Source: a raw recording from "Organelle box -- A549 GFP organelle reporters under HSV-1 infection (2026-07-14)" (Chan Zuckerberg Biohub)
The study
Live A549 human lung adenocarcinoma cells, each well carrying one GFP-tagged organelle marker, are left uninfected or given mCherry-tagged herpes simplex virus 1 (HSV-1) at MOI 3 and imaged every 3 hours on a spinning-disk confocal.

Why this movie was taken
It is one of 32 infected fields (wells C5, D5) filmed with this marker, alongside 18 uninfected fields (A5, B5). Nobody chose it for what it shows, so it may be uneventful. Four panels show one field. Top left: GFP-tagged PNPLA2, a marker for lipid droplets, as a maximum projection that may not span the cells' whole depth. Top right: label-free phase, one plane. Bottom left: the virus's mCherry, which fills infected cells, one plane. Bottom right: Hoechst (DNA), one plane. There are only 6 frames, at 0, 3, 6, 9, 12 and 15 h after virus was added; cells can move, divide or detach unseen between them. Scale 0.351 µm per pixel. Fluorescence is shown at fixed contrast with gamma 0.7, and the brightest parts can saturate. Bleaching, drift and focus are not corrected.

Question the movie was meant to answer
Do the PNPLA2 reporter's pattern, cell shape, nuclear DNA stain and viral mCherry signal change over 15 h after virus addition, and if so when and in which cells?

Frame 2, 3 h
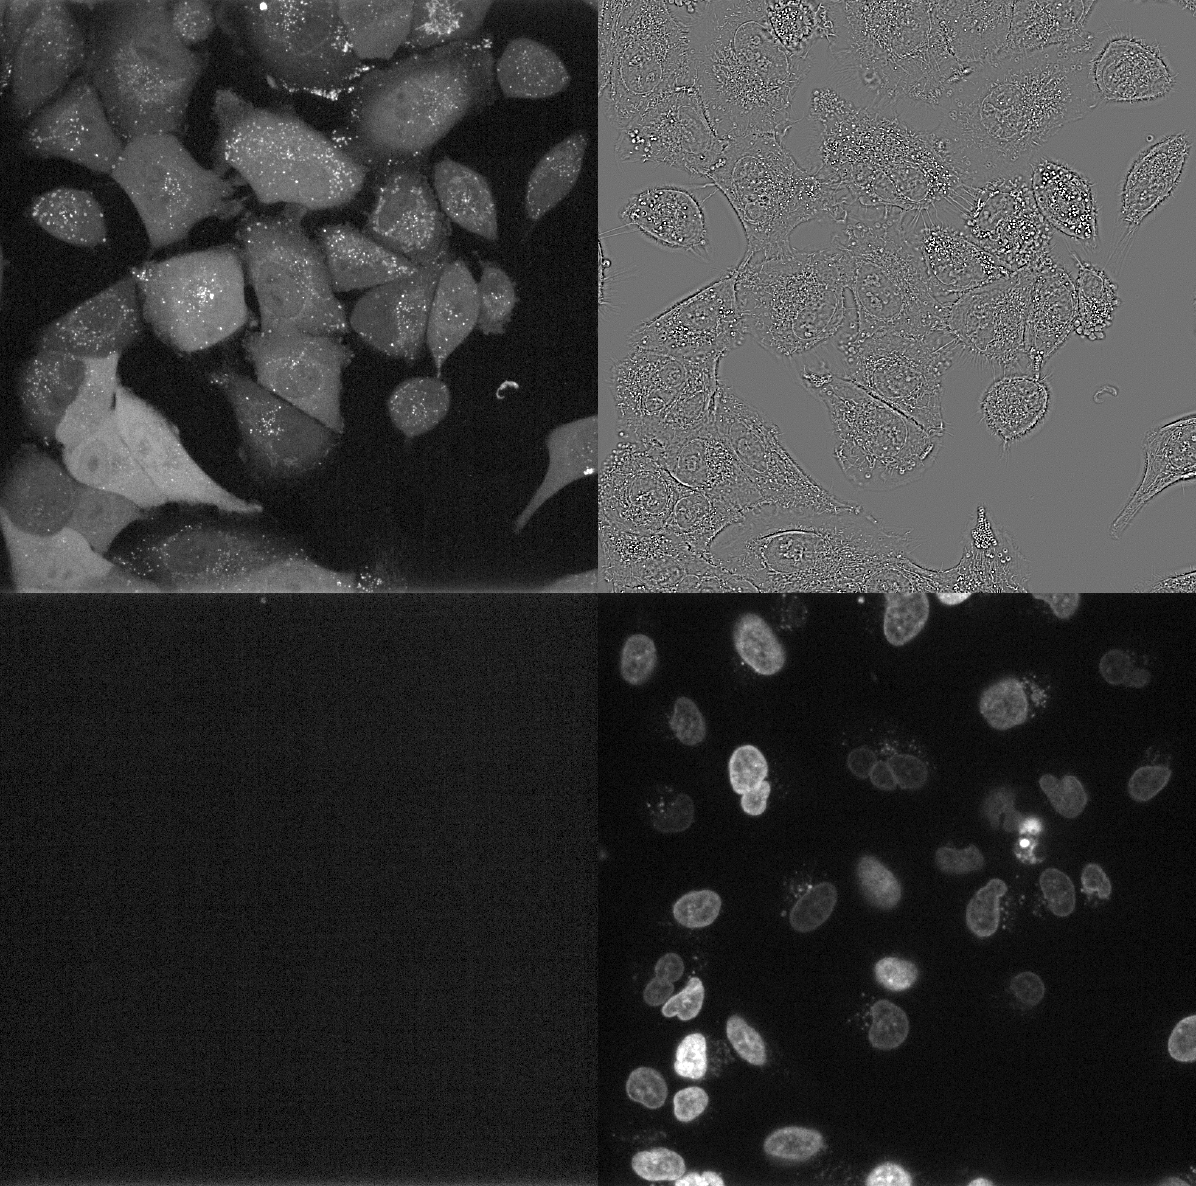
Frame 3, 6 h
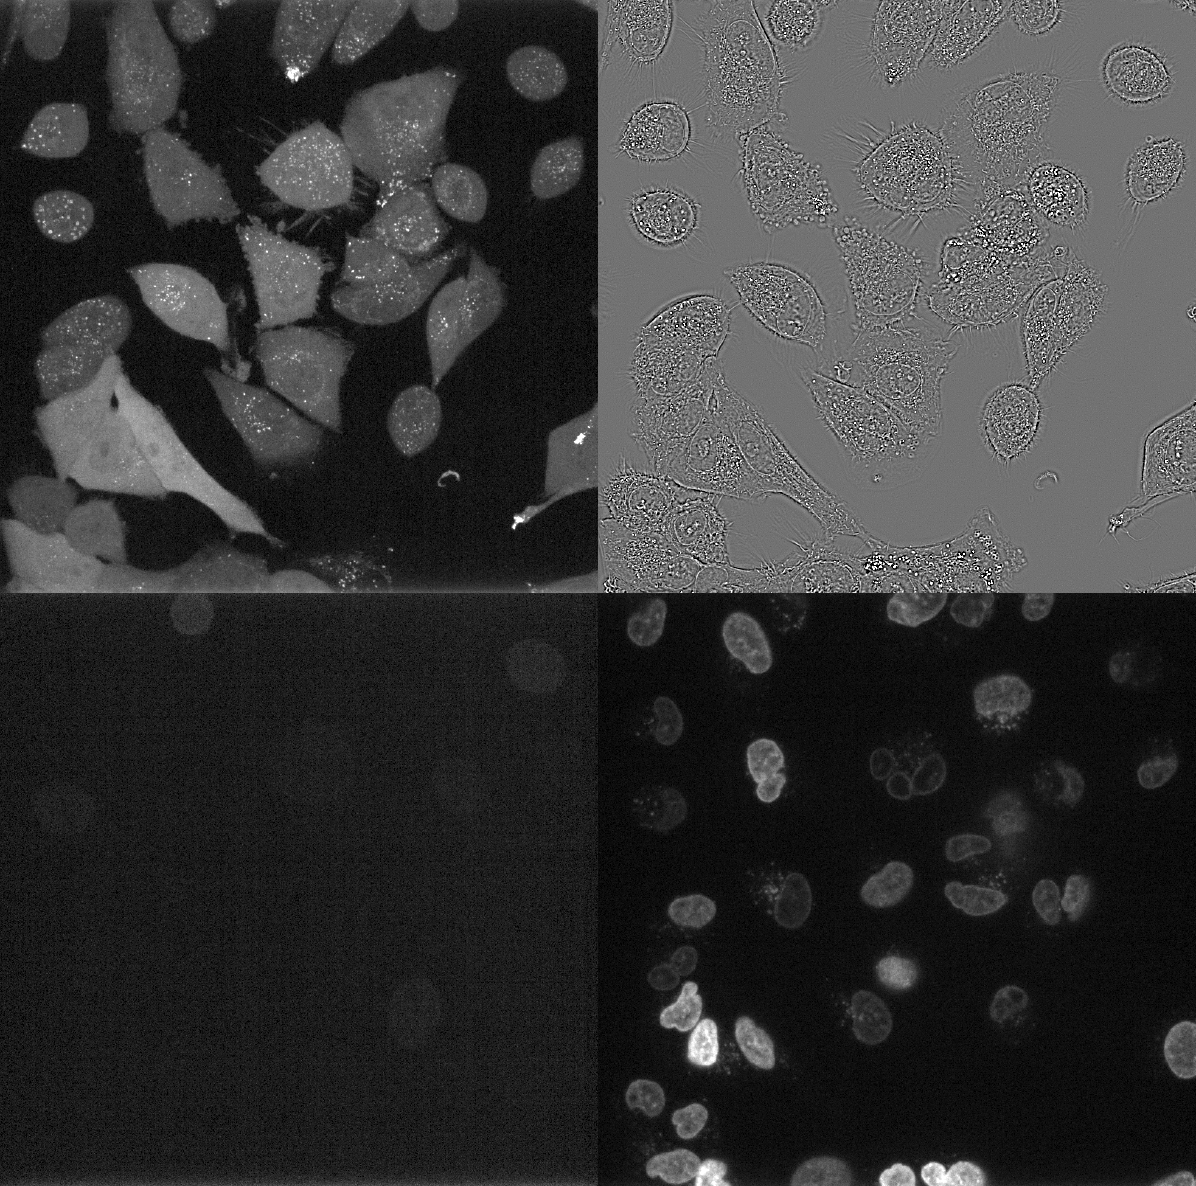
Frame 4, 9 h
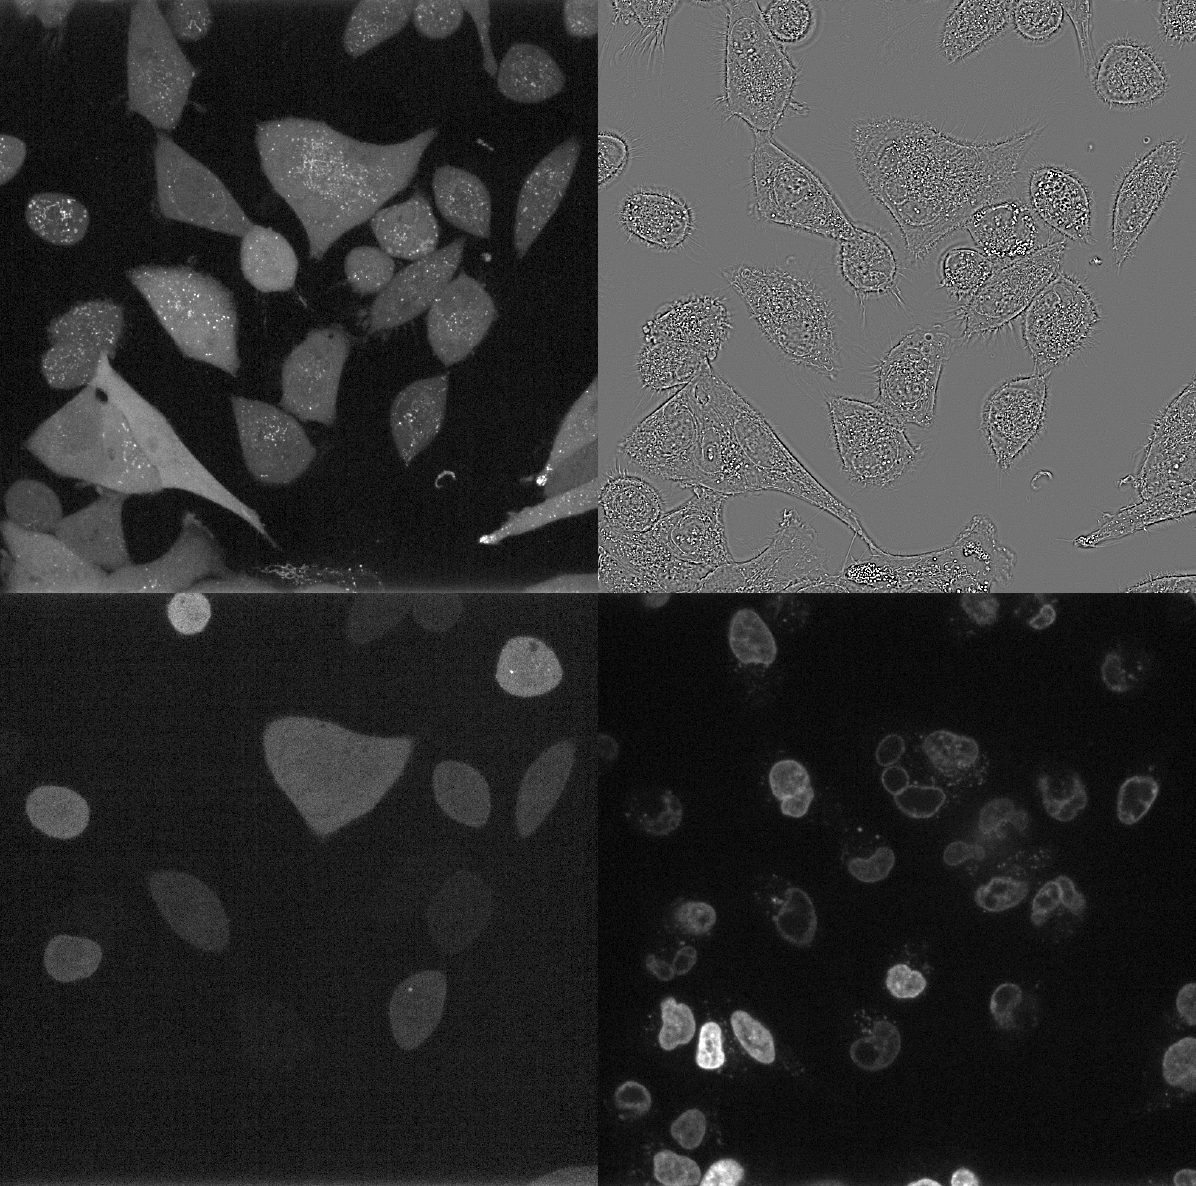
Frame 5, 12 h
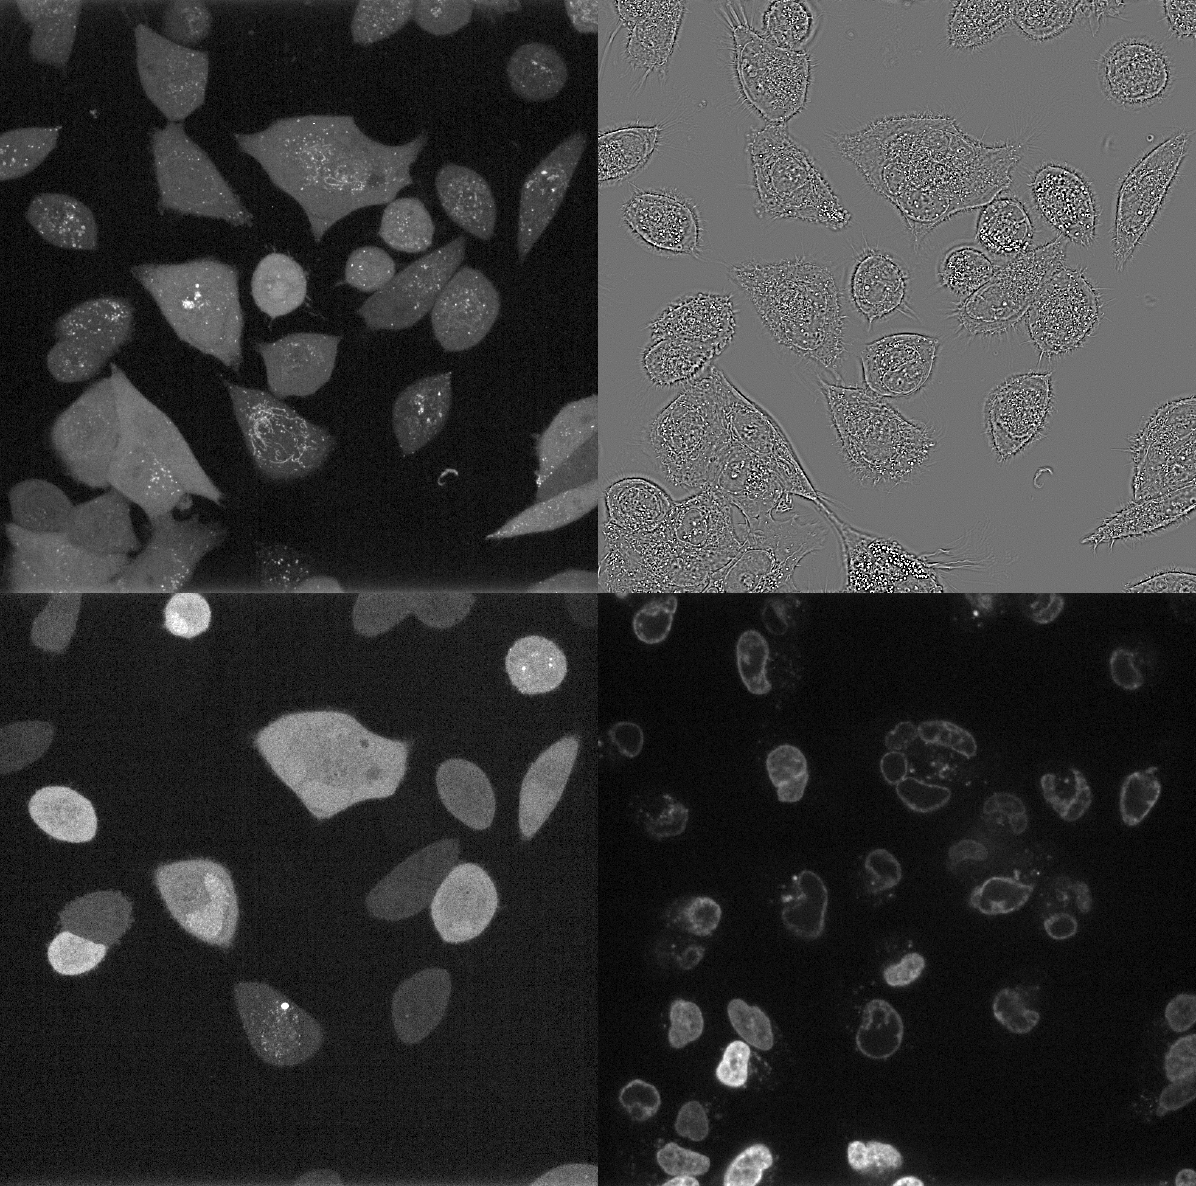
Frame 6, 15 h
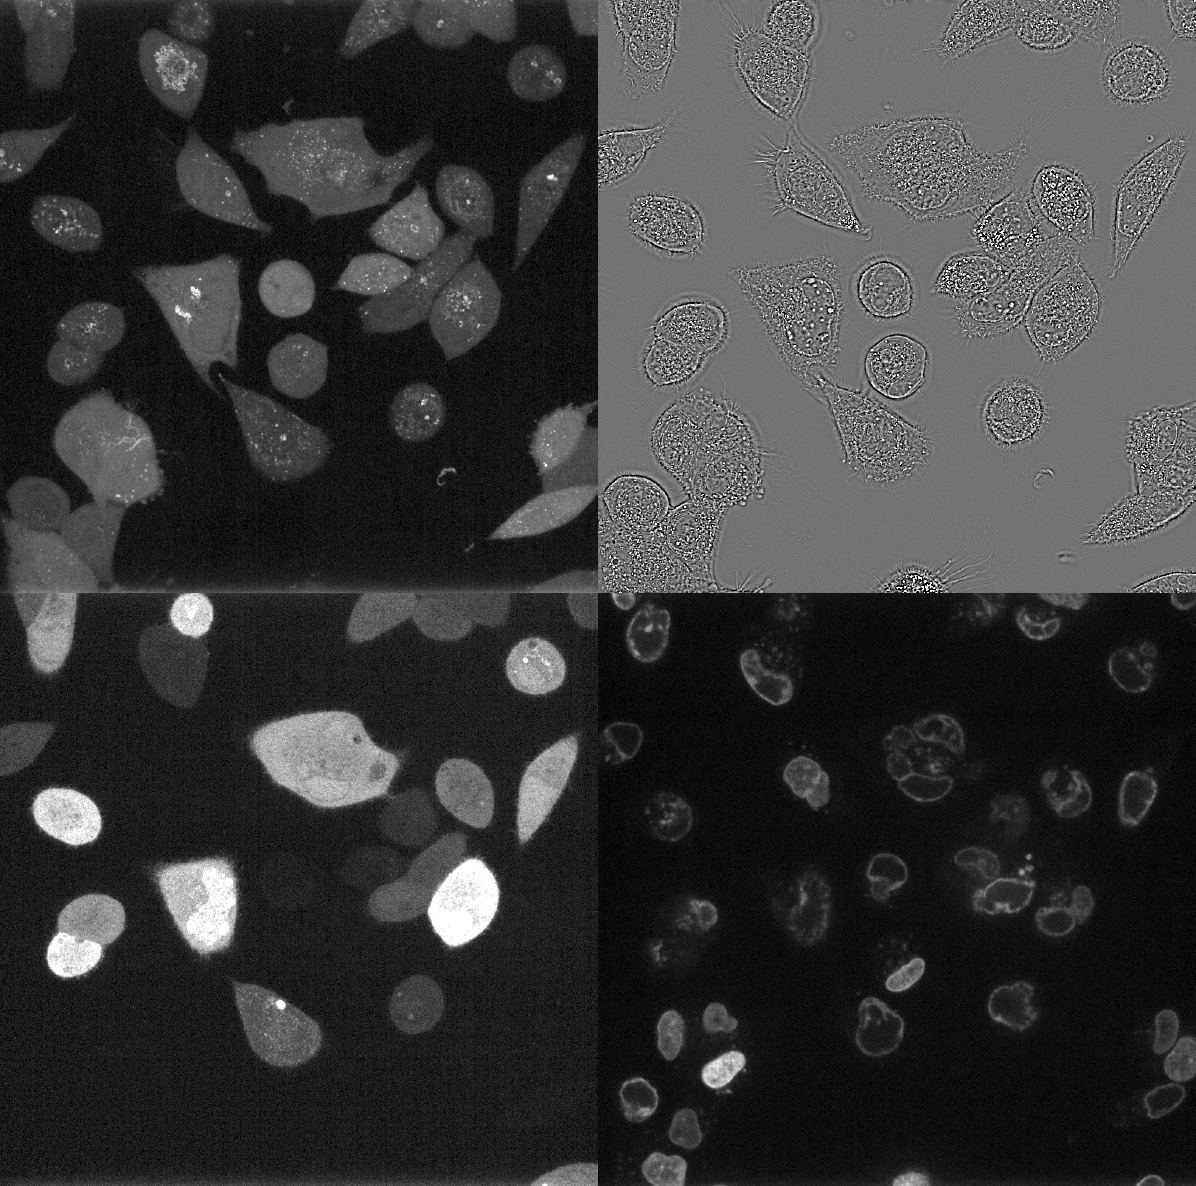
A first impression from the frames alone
Nuclei remodel into Hoechst rims with little or no viral mCherry. Frames: Hoechst has moved to a rim with a dim interior in cells at or barely above mCherry background. The round central cell is rimmed by 12 h but only faintly positive at 15 h, and a lower-left cell is rimmed from 9 h without clear signal. Known: HSV-1 replication compartments push chromatin outward. Inference: nuclear takeover may run hours ahead of the reporter, some virions may have lost or silenced mCherry, or exposed cells may change chromatin without productive infection. If so, mCherry-negative cells here cannot be counted as uninfected.

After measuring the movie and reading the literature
One hollow nucleus without the virus's red signal
In wells given red-glowing herpes virus, 1 of 36 strongly hollowed-out nuclei at 15 hours, and the same cell at 9 and 12 hours, had no detectable red signal; whether that cell was infected was not tested.

First, what is missing: no viral antigen, z-stack or replication inhibitor is available, so infection of a red-negative cell cannot be tested here. The one timing claim that could be tested, that nuclear change runs ahead of the reporter, came out against.

HSV-1 replicates in the nucleus and pushes host chromatin to its edge, so a Hoechst rim round a dim core is expected in infected cells. The reader saw such rims in cells with little or no viral mCherry.

One such cell is real. At the lower left of the main movie a nucleus goes from filled at 6 h to rimmed at 9, 12 and 15 h (rim index 0.97, 1.54, 1.81, 1.61), while the cell rounds and loses GFP puncta. Its mCherry stays at background by three measures. The second named cell, in the centre, is a weak expresser, just detectable at 12 h and clearer at 15 h, so the measurement can find a faint positive. The other nuclei named by the reader stay filled.

Across four infected fields the strong-rim, no-mCherry state is rare: 0 of 4 strongly rimmed nuclei at 6 h, 1 of 15 at 9 h, 2 of 35 at 12 h, 1 of 36 at 15 h, with either background correction. The lower-left cell is the 9 h and the 15 h case. The other 12 h nucleus, in C5_11, was red by 15 h. In two uninfected fields no nucleus in 559 measurements passed 1.4; three passed 1.3. Defocus therefore does not explain strong rims, but may explain weak ones.

Order of events: of 58 tracked nuclei, 1 was strongly rimmed before it was red, 10 were red first, 6 changed together and 22 were red without a strong rim. Only a loose cut gives 8 rim-first nuclei, about half unconvincing by eye. mCherry is usually the earlier sign of the two, not the later.

Best explanation (inferred): ordinary chromatin marginalisation with a variable, threshold-limited reporter. For the lower-left cell, very low expression, lost or silenced mCherry and non-productive infection all remain open.

Practical meaning, in this dataset only: 26 of 105 nuclei were red-negative at 15 h and one of these had a strong rim, so counting by mCherry misses few strongly rimmed cells.

The record has no paper. The rim is published with live Hoechst (PMC6832731), and infected cells lacking one reporter are published (PMC12153267). What remains new is one cell and a small count.

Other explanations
1. Single plane, focus or projection: Hoechst and mCherry are single slices (only GFP is projected). About 0.05 for strong rims: 0/559 controls above 1.4 although many are defocused, and the lower-left nucleus is sharp with a dark core in three frames. It can explain weak rims; 3 control measurements exceed 1.3. A z-stack was not available.
2. mCherry slice missing the cell: about 0.05; rounded neighbours in the same frames fill with mCherry. The relative plane of the two channels is unknown.
3. Detection limit and background: explains weak reporters such as the central cell. Cut-off 10-14 units against 1000-2000 in bright cells, about 1%. It cannot exclude a trace of mCherry in the lower-left cell.
4. Virions without mCherry, or silenced mCherry: about 0.2 for the lower-left cell; no evidence for or against.
5. Abortive infection or exposure-only change: about 0.2 for that cell. Against: rim and rounding resemble red neighbours. Needs antigen staining.
6. Apoptosis or dye toxicity: about 0.03; no fragmentation; no such rims in controls.
7. Tracking swaps over 3 h gaps: could alter the onset-order counts by a few nuclei; not the lower-left cell, which was followed by eye.

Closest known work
Nearest, PMC6832731 (opened): live Hoechst with EYFP-ICP4 HSV-1; chromatin marginalises as replication compartments enlarge. Same: the Hoechst rim. Differs: Vero and B cells, immediate-early nuclear reporter, reporter-negative cells not considered in the passages read.
PMC12153267 (opened): at MOI 5 in HeLa, 25% of cells at 24 h were positive for an immediate-early but negative for a late reporter. Same: an infected cell can lack one reporter. Differs: flow cytometry, no nuclear shape.
PMC7948757 (opened): ICP0/gC two-colour virus; wide spread of stages, rounding late. Differs: no rim scored against reporter in the passages read.
PMC10901367 (opened): reporter-negative neurons may be infected but silent. Differs: cell type, no nuclear shape.
PMC10374626 (opened): low-expression abortive infections in fixed HeLa.
PMC5671993, PMC5378911, PMC5473834: abstracts only.
Left as new: only a count of strong rims without mCherry in A549 at MOI 3 (1/36 at 15 h).

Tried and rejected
Went against my first draft: it said the rim-first form repeated in 3 of 3 movies. With the strict cut only 1 of 58 tracks is rim first. Viewed as pictures, about 4 of the 8 loose rim-first nuclei show a real partial rim while negative; the others look filled or kidney-shaped (my judgement). One of the 8 never clearly turned red (14 units, 7 by local method); the other 7 reached 165-1659 by 15 h. Lowering the mCherry cut from 12 to 10.2 moves one track from same-frame to mCherry-first. The uncorrected background drifted by up to about 17 units and was replaced. Border nuclei were dropped. One further weak rim-only track (D5_14, rim 1.27-1.30) was discarded as noise. Other fields and a third control were not examined.

